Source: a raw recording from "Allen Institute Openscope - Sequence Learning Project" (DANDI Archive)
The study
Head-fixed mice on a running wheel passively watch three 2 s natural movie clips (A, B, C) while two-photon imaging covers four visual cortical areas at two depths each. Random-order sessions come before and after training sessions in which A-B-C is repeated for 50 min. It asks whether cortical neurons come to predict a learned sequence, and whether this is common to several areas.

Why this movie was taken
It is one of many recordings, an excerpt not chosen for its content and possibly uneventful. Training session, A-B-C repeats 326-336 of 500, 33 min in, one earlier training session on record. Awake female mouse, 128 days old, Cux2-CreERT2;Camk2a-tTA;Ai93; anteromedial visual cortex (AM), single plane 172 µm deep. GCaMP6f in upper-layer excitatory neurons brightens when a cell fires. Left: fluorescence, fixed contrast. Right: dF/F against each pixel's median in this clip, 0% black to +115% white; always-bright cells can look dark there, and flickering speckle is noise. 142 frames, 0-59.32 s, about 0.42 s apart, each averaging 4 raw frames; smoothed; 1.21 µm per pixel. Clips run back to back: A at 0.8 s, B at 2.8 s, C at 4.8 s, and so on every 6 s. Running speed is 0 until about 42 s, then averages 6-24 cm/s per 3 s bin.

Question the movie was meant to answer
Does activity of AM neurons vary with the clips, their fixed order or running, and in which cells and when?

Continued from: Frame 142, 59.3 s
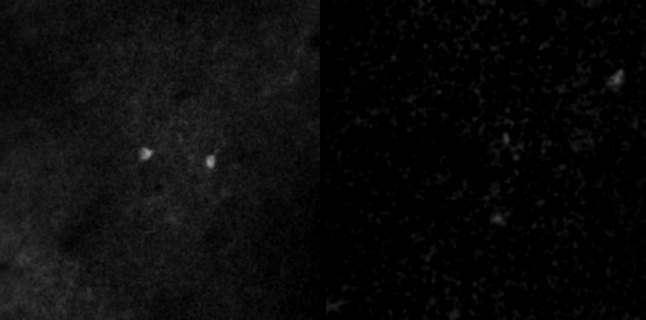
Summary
Layer 2/3 excitatory neurons in AM combine visual and state-related input under strong inhibition. Here they mostly fired sparsely, with activity passing between small groups while neuropil stayed near baseline. GCaMP6f reports calcium entering during spikes. In the left bright neuron it filled soma and dendrites during B at 3.4-3.8, 9.3, 15.1-15.6 and 27.8 s, probably as action potentials spread back through the arbor. Dendritic signal lasted roughly 0.8-0.9 s in each burst, whereas the soma took seconds to clear, perhaps through nuclear indicator or strong buffering. This neuron failed in the fourth B and in all of the last five. Its lower neighbour fired around the A-to-B switch in the first six repeats (2.9-33.2 s), then lost that response or kept it only weakly, but it also fired about 0.6 s into C and around the C-to-A switch. An upper-edge cell fired about 1 s into A in most repeats. The right bright neuron burst irregularly, in C at 23.6 s and in B at 27.8-28.2 s. Recruitment of other cells began near 37 s, peaked at 42.5 s as running started, and subsided while the mouse kept running.

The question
The movie answers it partly. Activity varied with sequence phase in several cells: the left neuron burst in four of the first five Bs (missed by 23.6 s), its neighbour fired near the A-to-B switch in six consecutive repeats, the short-process cell favoured B, and the upper-edge cell fired clearly 0.7-1.3 s into A in six of ten repeats (for example 1.7, 8.0, 32.0, 43.8 s), with extra rises at C's onset late in the clip. Within this clip the fixed order cannot separate content from learned position. For the upper-edge cell, a random-order recording of the same field two days earlier does: a cell at the same place fired about 1 s into all ten As, whatever came before, and at that phase in no other stimulus. No consistent anticipation appeared. Running was not needed for these responses. About five times more cells were active at once from 36 to 48 s than from 12 to 36 s, but this began before running and had ended by 48-54 s, when running was near its fastest. One bout cannot exclude a modest effect; in other work, speed correlates even negatively with activity in anterior extrastriate cortex (PMC8967903).

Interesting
First, the left neuron's bursts look like self-limited events that B can trigger but is not needed for. Starts and ends shifted together between repeats (first, third and fifth bursts), and in the earlier random-order recording, with the mouse running, probably the same cell burst eight times, six of them in grey screen. I am confident of the timing and of the loss after 28 s, unsure whether adaptation or state caused it. Following the cell across all 500 repeats with pupil tracking would test this.

Second, the neighbour has several preferred moments: the A-to-B switch, about 0.6 s into C (11.4, 29.4, 47.5 s) and the C-to-A switch (0.4, 18.9, 36.6, 54.7 s). The first weakened while the others persisted, so separate inputs may be gated independently. In mouse V1, neurons likewise have several precisely timed episodes in a movie whose gains change independently across weeks (PMC8397750). Confidence is moderate; shuffled clip order and spine imaging could test it.

Third, recruitment rose about 5 s before running and faded during it, suggesting an arousal change rather than locomotion itself. With one bout, and no pupil record, this is a guess; pooling many running onsets across the session would test it.

